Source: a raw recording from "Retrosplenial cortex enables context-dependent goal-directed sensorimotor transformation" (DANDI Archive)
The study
The authors ask how context changes the flow of cortical activity from sensation to movement. Thirsty head-fixed mice lick for water within 1 s of a 3 ms whisker deflection, rewarded only in one of two background noises (alternating every 20 trials); licking after a tone is always rewarded.

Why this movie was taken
It is one of many session recordings, not chosen for its content. Awake mouse PB188, jRGECO1a (line inferred): brighter means more population calcium, but blood volume and movement also alter brightness. Widefield view of left dorsal cortex through the skull; single cells not resolved. One dF/F panel (-4.2% black to +10.7% white), each pixel's 25th percentile subtracted, no haemodynamic, motion or bleaching correction. Anterior right, lateral up, midline along the bottom; top right corner is outside the brain. Approximate atlas positions (x, y %): whisker S1 (36,42), whisker S2 (34,26), tongue/jaw M1 (74,52), whisker M1/M2 (70,81), retrosplenial (43,90). Clip 0-29.85 s, 200 frames, 15 raw frames averaged (0.15 s each), 27.8 µm pixels. Pink noise (whisker rewarded). Whisker deflections at 2.9 and 20.0 s; first licks ~3.2 and ~20.2 s, both with water. Other movements are not listed.

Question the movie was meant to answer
Does cortical fluorescence change around rewarded whisker deflections and licking, and if so where and when?

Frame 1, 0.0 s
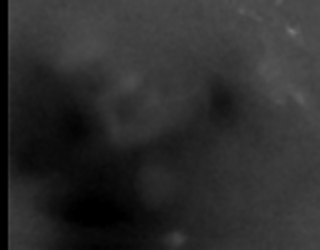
Through the skull we are looking at the left dorsal cortex of an awake, thirsty mouse, where jRGECO1a reports calcium summed over many neurons and their processes. Known anatomy gives the expected route. Whisker follicle afferents reach whisker S1 and S2 via brainstem and thalamus, these areas connect with whisker motor cortex, and tongue/jaw M1 helps drive licking. A 3 ms whisker flick should therefore be able to start activity in sensory cortex that is turned into a lick, and pink noise tells the mouse that this lick earns water. The recording tests where and when that happens, with the first deflection still 2.9 s away.

For now the cortex is in an uneven, low-calcium state: nearly the whole hemisphere sits below its own baseline and no area is active. Posterior and medial cortex, reaching toward retrosplenial cortex, is lowest (about -3.5%), with another low patch just lateral and posterior to tongue/jaw M1. Whisker S1 is less suppressed (about -1.5%), and only the lateral cortex beyond it comes close to baseline. This patchwork probably reflects ongoing spontaneous activity and arousal, perhaps with unlisted whisking, but regional blood volume could also darken the signal, and one frame cannot separate them. The small bright flecks at the anterolateral edge lie near or beyond the brain and are not evidence of neural activity.

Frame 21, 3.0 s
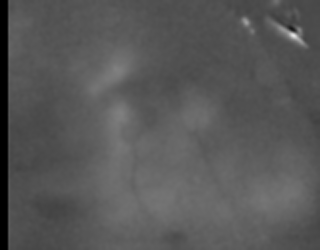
About 0.1 s after the whisker deflection, whisker cortex is probably starting its sensory response: two separate foci stand out near the atlas positions of whisker S2 and S1, as expected if thalamic input excites both. The S1 focus is the better evidence, because that spot was about 1.5% below baseline one step earlier and now rises above its surround. The S2 side is weaker evidence, since a streak at the S1/S2 border was already present at 2.7-2.9 s. Weaker elevations lie posterolateral to tongue/jaw M1 and in frontal cortex anterior to whisker M1/M2, before the first lick at about 3.2 s. These could reflect spread toward motor areas or movement already under way; the sharp displacement at the anterolateral edge suggests something moved.

The flick did not arrive on a quiet cortex. Central and mouth cortex fell deeply below baseline from about 0.8 to 1.7 s, while posterior, probably visual, cortex dipped repeatedly, swinging by several percent between successive steps until 2.3 s. By 2.0 s the S1/S2 belt was about as bright as now without any deflection. Such rapid reversals fit synchronized spontaneous activity better than slower blood-volume changes. Brightness alone therefore does not prove an evoked response; the case rests on timing and the newly formed S1 focus.

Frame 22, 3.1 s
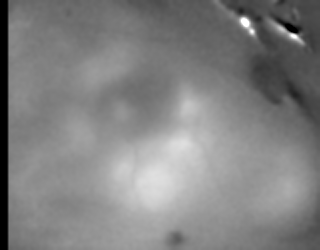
Cortex has gone within one 0.15 s step from a faint whisker response to a broad sensorimotor surge, just as the first lick is due. Almost the whole hemisphere brightens, but the strongest signal lies medial and anterior to whisker S1, in a chain of separate patches. By the known mouse body map, these probably cover trunk, hindlimb and forelimb cortex, with a smaller lateral patch near mouth cortex. Frontal cortex rises too, while tongue/jaw M1 and whisker M1/M2 brighten without being the peaks.

Whisker S1 keeps a small focus within a relatively dim surround, and S2 is a diffuse band. The surge is therefore not simply growth of the whisker foci. More likely the mouse is moving its body and mouth to lick, combining motor commands with sensory feedback; signals relayed from whisker cortex may contribute. Stronger displacement at the anterolateral edge supports movement but also warns of artefact. Blood volume usually changes too slowly to explain this jump, whereas the patchy pattern argues against motion alone.

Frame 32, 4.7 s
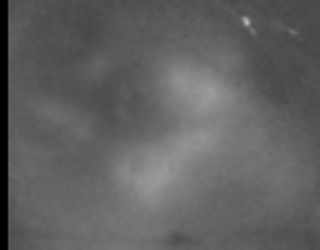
Cortex has shifted from the broad surge to a mouth-centred state, as expected once the mouse is licking and tasting water. By 3.5 s the small lateral patch has grown into the strongest focus, posterolateral to tongue/jaw M1, where known maps place orofacial S1. A weaker arm runs from it through tongue/jaw M1 to frontal cortex. Touch from tongue, jaw and spout probably sustains this focus to 4.3 s, while the frontal arm fades sooner, so motor drive may be strongest early in the bout. Frames of 0.15 s cannot separate individual licks.

The presumed trunk/limb cortex weakens to 3.6 s, then re-forms a focus from 3.75 to 4.2 s as edge displacement increases again, suggesting renewed body movement. Whisker S1 stays relatively dim, so its brief input does not dominate this phase.

By 4.7 s the mouth focus has roughly halved from its plateau and the trunk/limb focus has eased, but both still stand about 4% above baseline, while whisker S1 and lateral cortex are close to baseline. Licking may be slowing, with adaptation, calcium clearance or increased blood volume also possible.

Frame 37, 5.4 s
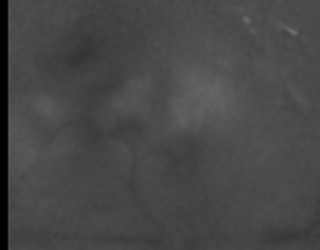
The sensorimotor response is collapsing back to baseline, probably because licking and body movement are easing. The medial focus, in presumed trunk/limb cortex, fades first and is nearly gone by 5.3 s, taking with it the bridge toward mouth cortex. The orofacial focus outlasts it, shrinking to a weak patch by 5.4 s, so mouth input or residual calcium probably persists after body-related activity wanes.

A dark, vessel-like line sharpens over medial cortex from 5.0 s and stays in place, with a fainter one posteriorly. The same line was already there before the deflection and was lost during the surge, so it mainly marks the tissue returning to its earlier state rather than a new vessel dilation. A delayed rise in blood volume about 2 s after the surge could still exaggerate the decline, including the dark patch between the former foci, but the line is not evidence for it.

A faint patch re-forms near whisker S1 without a deflection, perhaps from self-generated whisking or spontaneous activity.

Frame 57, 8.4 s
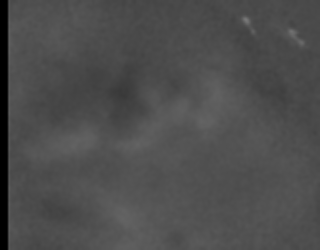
Cortex does not settle after the reward: it produces a new sensorimotor event, then a posterior one, with no listed deflection. Presumed orofacial S1 brightens again by 5.8 s, perhaps from renewed licking or mouth movement, so the earlier collapse was only a pause. Posterior cortex, by known maps probably visual areas, partly sits below baseline then, but by 6.5 s is the strongest region. Its sharp anterior border and rapid reversal favour coordinated area-wide neural activity, perhaps arousal, an unlisted visual input or spontaneous synchrony.

That patch has largely faded by 7.4 s. From 6.9 s, active cortex partly surrounds a dim whisker S1; body movement or a travelling spontaneous event could do this. At 7.5 s the core itself switches on for one step, as a compact focus at the same whisker S1 point that lit up after the deflection, alongside a lateral, perhaps auditory, patch. Self-generated whisking or spontaneous firing can therefore produce an S1 focus without a flick. A weak band reaches frontal cortex at 8.0 s, and by 8.4 s only faint patches remain.

The medial vessel line turns from dark to bright by about 6.0 s while edge displacement persists, so tissue shift or blood volume is also shaping the signal.

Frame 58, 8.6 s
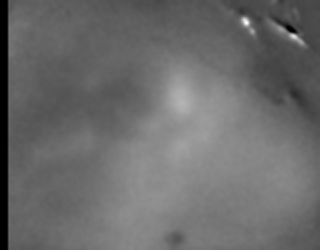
Sensorimotor cortex abruptly switches on again without a listed whisker deflection, probably because the mouse has started moving its mouth and perhaps its body. Within 0.15 s, presumed orofacial S1 becomes the strongest focus, while a broader rise takes in tongue/jaw M1, frontal cortex and medial cortex, including whisker M1/M2. A weaker patch medial to the mouth focus may be forelimb cortex. Whisker S1 stays comparatively dim and posterior cortex rises much less, so whisker input does not look like the driver.

Stronger displacement at the anterolateral edge at the same moment supports movement, though it could also add to the brightness change. The jump is too fast for a typical blood-volume response, and a compact focus is hard to explain by motion alone. A spontaneous lick would fit, combining motor commands, touch feedback and arousal.

A broad surge can therefore arise without a deflection, so much of the 3.1 s surge may also have been movement-related. Here, however, mouth cortex rather than presumed trunk/limb cortex dominates from the first frame.

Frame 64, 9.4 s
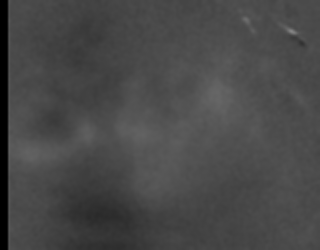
Sensorimotor cortex completes a brief event that peaks and collapses in under a second, as a short movement would produce. Presumed orofacial S1 is brightest at 8.7 s, with an active band running through tongue/jaw M1 to frontal cortex and a medial arm into presumed limb/trunk cortex. Whisker S1 stays dim inside this surround. The mouth focus holds near 7% to 9.0 s, then drops sharply by 9.2 s.

Edge displacement persists to 9.0 s and falls in the same step, supporting a movement that stopped. From there the mouth signal roughly halves every 0.15 s (7.0, 3.7, 2.0, 0.8%), which calcium clearance alone could allow: half-decay is 0.11-0.18 s in Thy1-jRGECO1a mice, though nearer 0.4 s with viral expression (PMC6181368). The mouth population probably stopped firing almost at once, and lost motion artefact may add to the fall. This bout is much shorter than the one after the reward, as might follow a few dry licks.

A compact medial patch at 9.3 s outlasts the mouth focus, reversing the earlier order, so body and mouth signals can end separately. By 9.4 s posterior medial cortex, toward retrosplenial cortex, has darkened, perhaps through reduced firing or a delayed blood-volume rise.

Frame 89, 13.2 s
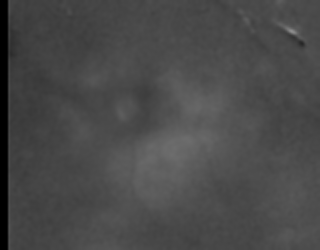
Cortex makes two more sensorimotor surges separated by a quieter, patchy state, with no listed deflection. Posterior cortex, probably visual, dips at 9.6-9.9 s and its medial part brightens at 10.1 s. From 10.5 s frontal and sensorimotor cortex surge, with foci in presumed forelimb cortex and orofacial S1; mouth cortex peaks at 11.0 s while whisker S1 stays dim. Edge displacement rises sharply, so another spontaneous mouth and forelimb movement is likely, with some artefact.

The surge is gone by 11.4 s, leaving posterior patches. At 11.9-12.2 s presumed mouth, forelimb and central cortex falls 1-2% below baseline while small spots near whisker S1 stay raised, and by 12.3 s a posterior patch is bright instead. Delayed vessel dilation could contribute, but a similar dip preceded any deflection, so synchronized silence as the mouse becomes still is also plausible.

Then at 12.8 s sensorimotor cortex switches on again in one step, together with edge displacement. Presumed orofacial S1 reaches about 6% at 12.9 s, with forelimb, trunk/hindlimb and frontal cortex also raised, so a brief mouth and limb movement is likely. A small spot at whisker S1 appears inside its dim surround, perhaps from self-generated whisking. By 13.2 s only a fading trunk/limb and mouth remnant and that spot are left.

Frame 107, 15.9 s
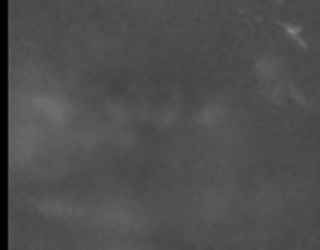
Cortex swaps movement-like activity for local rises and falls that suggest quiet wakefulness, with no listed deflection. Presumed trunk/limb cortex fades by 13.7 s, leaving a compact focus near orofacial S1. This focus shifts about 0.3 mm posteriorly by 14.1 s, toward whisker S1, so it no longer marks mouth cortex alone; a slow local wave or successive neighbouring face areas could explain it. Posterior cortex, probably visual, then brightens, along with a brief lateral patch, perhaps auditory. By 14.4 s a patch at whisker S1 joins in.

Whisker S1 drops below baseline at 15.0 s while posterior cortex stays raised. At 15.5 s much of cortex dims and a posterolateral spot falls deepest. By 15.75 s whisker S1 and that posterior area are raised again, followed at 15.9 s by a weak streak near retrosplenial cortex and faint patches from whisker S1 toward mouth cortex. Reversal within 0.3-0.45 s fits populations falling silent and re-firing together better than blood-volume change, and it favours the synchronized-silence reading of the 12.0 s dip.

The sharp frontal-lateral pattern stays almost fixed from 13.7 s while activity changes elsewhere, so it is probably a lasting small displacement rather than firing.

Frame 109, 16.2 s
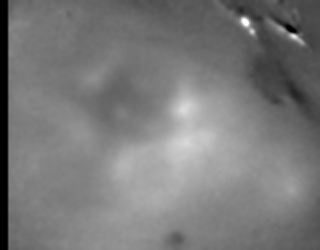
Sensorimotor cortex launches another broad surge with no listed deflection, probably as the mouse begins moving its body and then its mouth. At 16.1 s a diffuse rise spans presumed trunk/limb cortex and a separate frontal patch, while whisker S1 stays dim. By 16.2 s distinct foci emerge in presumed orofacial and forelimb cortex, with weaker ones in presumed trunk/hindlimb and frontal cortex. Unlike at 8.6 s, the mouth focus follows the broad rise, so limb or postural activity, or arousal, may lead.

Edge displacement jumps with the first rise, and the dark spot that appears near the midline in that step is probably a shifted vessel. Motion may therefore inflate the diffuse rise, but hardly explains the foci sharpening afterward while displacement changes less.

The layout resembles the 3.1 s surge, including a patch near S2, which weakens any claim that that surge was specific to the whisker flick. The whisker S1 spot differs: here it stands out only about half as strongly from its surround as at 3.1 s, and it appears with the mouth and limb foci rather than before the broad rise, as it did at 3.0 s. The S1 spot's timing, not the surge, is what still points to the flick.

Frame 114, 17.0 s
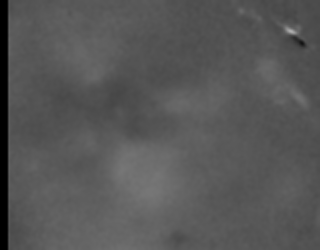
Activity shifts from mouth to body cortex, then the surge shuts down, as a brief movement with separate oral and postural phases would produce. Presumed orofacial S1 stays strong to 16.4 s, while the forelimb focus is already losing its edge. By 16.5 s the medial patch, in presumed trunk/hindlimb cortex, matches or exceeds the weakening mouth focus, and it is the clearest remnant at 17.0 s. Frontal cortex fades more gradually and is nearly gone by then. This repeats the mouth-before-body ending at 9.3 s, so posture may keep adjusting after mouth movement stops.

Two patches flank whisker S1 from 16.4 to 16.8 s, one near S2 and one posteromedial, probably parietal association cortex, while S1 itself stays dim. They may carry body-related or multisensory signals; local inhibition could help keep S1 low, but this recording cannot show that.

Edge displacement eases by 16.8 s, then reverses sign at 17.0 s. Movement probably ends or changes direction, so motion may exaggerate the steep final fall.

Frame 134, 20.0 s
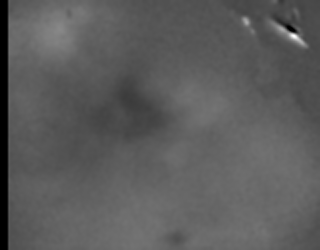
Cortex passes from quiet local fluctuations into a broad rise at about the time of the second deflection. By 17.4 s the trunk/hindlimb focus is gone, and cortex near tongue/jaw M1 and part of whisker S1 dip to or slightly below baseline. Edge displacement then stays nearly constant, so the mouse is probably still. A posterior patch, probably higher visual or parietal cortex, is raised at 18.0-18.9 s yet deeply dark at 19.5 s, while neighbouring cortex is bright. From 19.4 to 19.7 s a spot at whisker S1 is also bright, before any deflection, and it has faded by 20.0 s. Such local reversals fit small populations alternating between firing and silence.

At 20.0 s frontal and medial cortex rise diffusely, and edge displacement and the midline vessel spot return. Movement has probably begun, inflating the rise. Whisker S1 is only around baseline and S2 has no clear focus, unlike at 3.0 s; the frame may include too little time after the deflection, or ongoing activity may mask a response. The posterolateral patch, perhaps auditory cortex, was already bright at 19.5 s, so the deflection did not start it.

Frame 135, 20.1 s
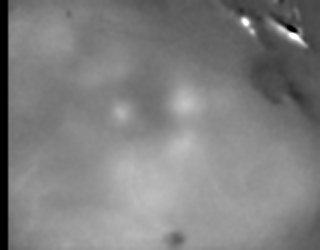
Whisker cortex now probably responds to the second deflection, while sensorimotor cortex surges around it as the lick approaches at about 20.2 s. A compact focus stands out at whisker S1, which was around baseline one step earlier and now reaches about 4-5%, and a weaker, diffuse streak rises near S2. The S1 timing and position match the 3.0 s response and suggest that the previous frame held too little time after the flick. This is the sharpest S1 focus so far, several times sharper than the faint spot in the undeflected 16.2 s surge. That favours sensory input, though weaker spontaneous spots occurred at the same place at 7.5 and 19.4 s, so self-generated whisking could contribute.

Presumed orofacial and forelimb cortex form separate foci in the same step, and presumed trunk/hindlimb cortex brightens broadly. Mouth and limb activity has therefore joined the whisker response within 0.15 s, too coarse to show whether one drives the other. Stronger edge displacement and new darkening in anterolateral cortex indicate movement, which may inflate the near-global rise but hardly explains the compact foci.

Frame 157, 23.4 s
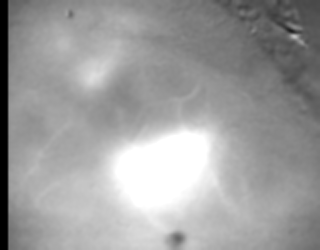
Cortex moves from licking into what is probably a vigorous whole-body movement. The whisker S1 focus is gone by 20.7 s, as expected for a brief sensory input. Presumed orofacial S1 is already near its peak of about 8% at 20.4 s and holds around 7% to 21.3 s, with an arm toward frontal cortex, as after the first reward. By 21.8 s it has collapsed, so licking has probably eased.

Presumed trunk/hindlimb cortex, which re-formed a focus by 21.3 s, dips and then condenses from 21.9 s into a strong one holding near 6-7%. A posterior S2 patch and a weaker posterolateral one, probably higher visual cortex, are also raised, while frontal and mouth cortex return to near baseline. Between 22.8 and 23.4 s the limb focus climbs beyond the +10.7% display limit and spreads toward forelimb cortex, so its true peak is hidden. The rest of cortex brightens less, and whisker S1 stays comparatively dim.

A postural push or struggle would combine motor commands with limb and trunk feedback. Fine vessel outlines and altered edge displacement confirm tissue shift, but motion alone hardly explains such a large local rise. Abnormally synchronous firing is possible, though the build-up over more than a second favours movement.

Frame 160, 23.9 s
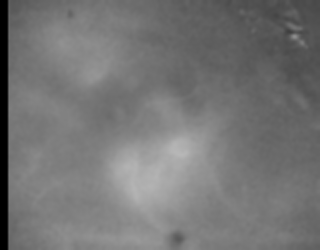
Presumed trunk/hindlimb cortex switches off almost as abruptly as it surged, as its population stops firing together and calcium is cleared. The area above the display limit shrinks at 23.6 s and is gone by 23.7 s, and at 23.9 s the limb areas still stand about 6% above baseline. As it falls, the focus resolves into a broad posterior part, presumably trunk/hindlimb, and a compact anterolateral part, presumably forelimb. Several body areas were therefore probably co-active.

The posterior S2 patch fades over the same steps, suggesting shared drive or connected populations, while frontal and lateral cortex dim and whisker S1 falls too. Edge displacement and vessel outlines weaken from 23.7 s, so a movement probably ended, and lost artefact may add to the fall.

The peak exceeds every earlier bout here (about 9% at most), so abnormal synchrony deserves mention: some GCaMP6 mice show brief epileptiform events above 10% in widefield signals (PMC5604087). Those are short flashes, and comparable interictal spikes last under 0.2 s, whereas this event tops about 2 s of raised limb activity and stays above 8% for over half a second. Movement therefore remains the better reading, but behavioural video or electrophysiology would be needed to settle it.

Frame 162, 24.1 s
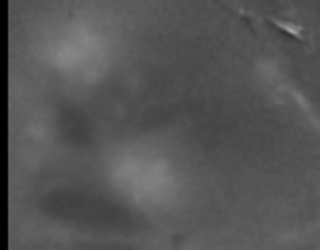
Presumed limb/trunk cortex finishes shutting down one body area at a time, probably as movement ends. The compact forelimb focus loses its peak by 24.0 s and is gone by 24.1 s, while presumed trunk/hindlimb cortex keeps a weaker, rounded patch, from continuing postural input or residual calcium.

The posterior S2 focus falls along with the limb signal, so a shared drive for those two still fits. A patch about 0.4 mm lateral to it, probably auditory cortex, instead holds near 4% at 24.0 s and outlasts both. Lateral cortex is therefore not simply following the limb areas; sound from the movement or spontaneous activity could keep it raised.

Whisker S1 and most of the remaining cortex return near baseline, while posterior medial cortex, toward retrosplenial cortex, and an area posterior to S1 dip slightly below it at 24.1 s. Synchronized silence could explain these dips, with delayed blood-volume rise contributing. The midline vessel spot fades and edge displacement changes form in the same step, so tissue shift probably exaggerates the near-global drop.

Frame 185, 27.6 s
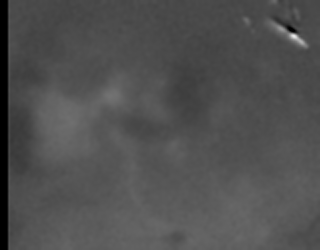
Posterior cortex, probably visual, swings between raised and suppressed states while limb/trunk cortex goes quiet. The trunk/hindlimb and posterolateral patches are gone by 24.8 s, as presumed visual cortex dips. It is raised at 25.4 s with a streak toward retrosplenial cortex, then falls silent in two pulses. It drops to about -3% at 26.0 s, is back above baseline one step later, and falls again past the -4.2% display limit at 26.4 s before recovering mostly by 26.6 s and fully by about 26.9 s. The first dip extends toward retrosplenial cortex, while a lateral, perhaps auditory, patch stays raised beside it.

Reversals of 3-4% within 0.15 s are too fast for blood volume, edge displacement hardly changes, and visual cortex in a tdTomato control clip never changes by even 1% per step. The likeliest cause is many neurons falling silent together, with calcium clearing, then re-firing. Bouts of about 5 Hz oscillation shared by visual and retrosplenial cortex are known in awake mice (PMC12894671); this could be a related rhythm, but 0.15 s frames cannot resolve its rate.

A streak at the S1/S2 border flares at 26.9 s and patches around whisker S1 follow, perhaps from whisking. Edge displacement changes sharply at 27.6 s, so the mouse may be moving, but no broad sensorimotor surge accompanies it.

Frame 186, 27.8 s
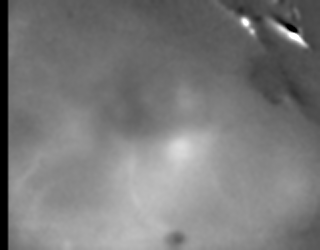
Sensorimotor cortex switches on again without a listed deflection, probably because the mouse has begun a movement led by the forelimb or posture. Within 0.15 s presumed forelimb cortex becomes the strongest focus, growing where a faint spot already stood at 27.6 s. Presumed trunk/hindlimb and medial cortex brighten broadly, and frontal cortex rises more weakly. Presumed orofacial S1 shows only a faint patch, unlike the mouth-led start at 8.6 s, so licking need not be the first action.

Whisker S1 stays dim and the patch near the S1/S2 border no longer stands out, arguing against whisker input as the trigger.

Edge displacement increases, anterolateral cortex darkens, and the midline spot and thin vessel lines sharpen. Tissue shift therefore probably inflates the diffuse rise, but hardly explains the compact forelimb focus. The displacement change at 27.6 s, which I noted had no surge, now looks like the start of this movement, with the surge one step later.

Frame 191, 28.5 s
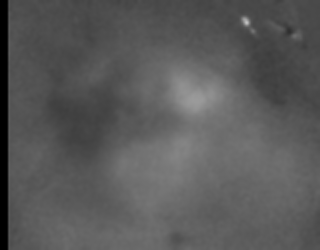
Activity passes from limb to mouth cortex and then the surge dies away, as a posture- or forelimb-led movement ending in licking or other mouth movement would produce. At 27.9 s presumed trunk/hindlimb cortex joins the forelimb focus while presumed orofacial S1 sharpens. By 28.1 s the mouth focus is strongest, with a broad frontal rise, and forelimb cortex is already losing its peak. Grooming could recruit areas in this order too, but only behavioural video could tell.

Mouth cortex outlasts the limb areas, becoming a weaker, broader patch by 28.5 s. This reverses the mouth-before-body ending of 17.0 s, so these areas are not locked into one sequence. Weak patches flank dim whisker S1 again, as in that earlier bout, then fade.

Edge displacement weakens from 28.2 s and is small by 28.5 s, so movement is probably ending and lost artefact steepens the near-global fall. Cortex posterior to S1 dips slightly below baseline, perhaps through reduced firing, with delayed blood-volume rise also possible.

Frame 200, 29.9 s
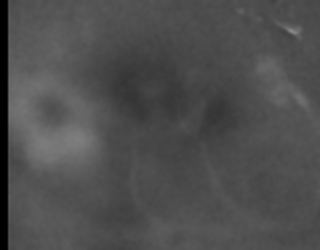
Cortex leaves the movement-like state and returns to local, alternating activity, as in quiet wakefulness. Presumed orofacial S1 is nearly silent by 28.8 s, while a patch in posterior, probably visual, cortex switches on and persists. Edge displacement then barely changes, so the mouse is probably still and motion explains little of what follows.

Presumed mouth and forelimb cortex dips below baseline at 29.4 s as cortex at the anterior side of whisker S1 brightens slightly without a deflection, perhaps from whisking or spontaneous firing. The deepest dip lies more medially at 29.7 s and largely refills by 29.9 s, when whisker S1 and cortex near tongue/jaw M1 are low instead. The posterior patch now forms a ring around its own small dark core. Such fast swaps favour local populations falling silent and re-firing, though blood volume may add a slower decline; the faint medial vessel lines fit this or slight displacement.

Across the clip, a compact whisker S1 focus follows both deflections, clearest at 20.1 s, with weaker S2 signals. Smaller S1 spots and similar broad surges also occur without deflections, so neither is unique to whisker input, but the surges are the less specific of the two.

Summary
Left dorsal cortex in this thirsty mouse alternated between quiet, patchy activity and brief sensorimotor surges, reported as population calcium by jRGECO1a. From known anatomy, a whisker flick reaches whisker S1 and S2 via thalamus, and frontal and tongue/jaw motor areas help turn it into a lick. A compact whisker S1 focus with a weaker S2 signal appeared at 3.0 and 20.1 s, just after the two deflections. Broad sensorimotor surges accompanied them (3.1 and 20.1 s), then presumed orofacial S1 dominated, probably through licking and tongue or jaw touch (to about 4.3 s, and to about 21.4 s). Similar surges arose without deflections at 8.6, 10.5, 12.8, 16.1 and 27.8 s, with edge displacement suggesting movement. Presumed limb/trunk cortex exceeded the display limit around 23.4 s, then shut down by about 24.8 s. Between surges, areas reversed within half a second or less, and posterior cortex fell past the lower limit at 26.4 s. The clip ended with a posterior ring of raised activity while whisker S1 and cortex near tongue/jaw M1 were low (29.9 s).

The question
Partly. Fluorescence changed around both rewarded deflections: a focus at whisker S1 with weaker S2 (3.0 and 20.1 s), then or simultaneously a rise across limb, mouth, tongue/jaw and frontal cortex (3.1 and 20.1 s), then a mouth focus during probable licking (3.5-4.3 and 20.4-21.4 s). The S1 focus is the best evidence for a sensory response. It was the sharpest of the clip at 20.1 s, and in another clip of this mouse a focus appeared at nearly the same point after an unrewarded deflection without a lick. It is not conclusive, because smaller S1 spots appeared without deflections at 7.5 and 19.4 s, the S1/S2 belt was about as bright at 2.0 s, and an S1/S2-border streak preceded the first deflection. The surges are not specific, because the undeflected one at 16.2 s looks much alike; widespread activity in a related delayed whisker task also largely followed movement (PMC8285666). Two trials, 0.15 s frames, unlisted movements and uncorrected motion and blood signals prevent ordering areas causally. With only pink noise and rewarded trials, context cannot be tested.

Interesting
1. Whisker S1 stayed dim inside most surges (8.7, 16.2, 27.8 s). Local inhibition or simply little whisker input could explain this; the pattern is fairly certain, the cause is not. Whisker video with interneuron imaging or silencing would test it.

2. Presumed limb/trunk cortex produced one outsized event (23.1-23.7 s) on top of about 2 s of raised activity. A struggle or postural push could cause it. Abnormal synchronous firing is less likely, because known epileptiform flashes are shorter (PMC5604087), but it is not excluded. The event is clear, though clipping hides its peak; body video and simultaneous electrophysiology would separate the causes.

3. Quiet cortex fell below baseline and refilled quickly (0.8-2.0, 15.5-15.8, 26.0-26.9 s), in posterior cortex within single 0.15 s steps. Populations may fall silent and re-fire together in quiet wakefulness. I am fairly confident that this is neural, because blood volume is slower, edge displacement hardly changed from 25.4 to 27.0 s, and visual cortex in a calcium-insensitive control never changed by 1% per step. Haemodynamic correction, faster frames, pupil tracking and local spike recordings would test it, and many trials could show whether such a state alters whisker responses.

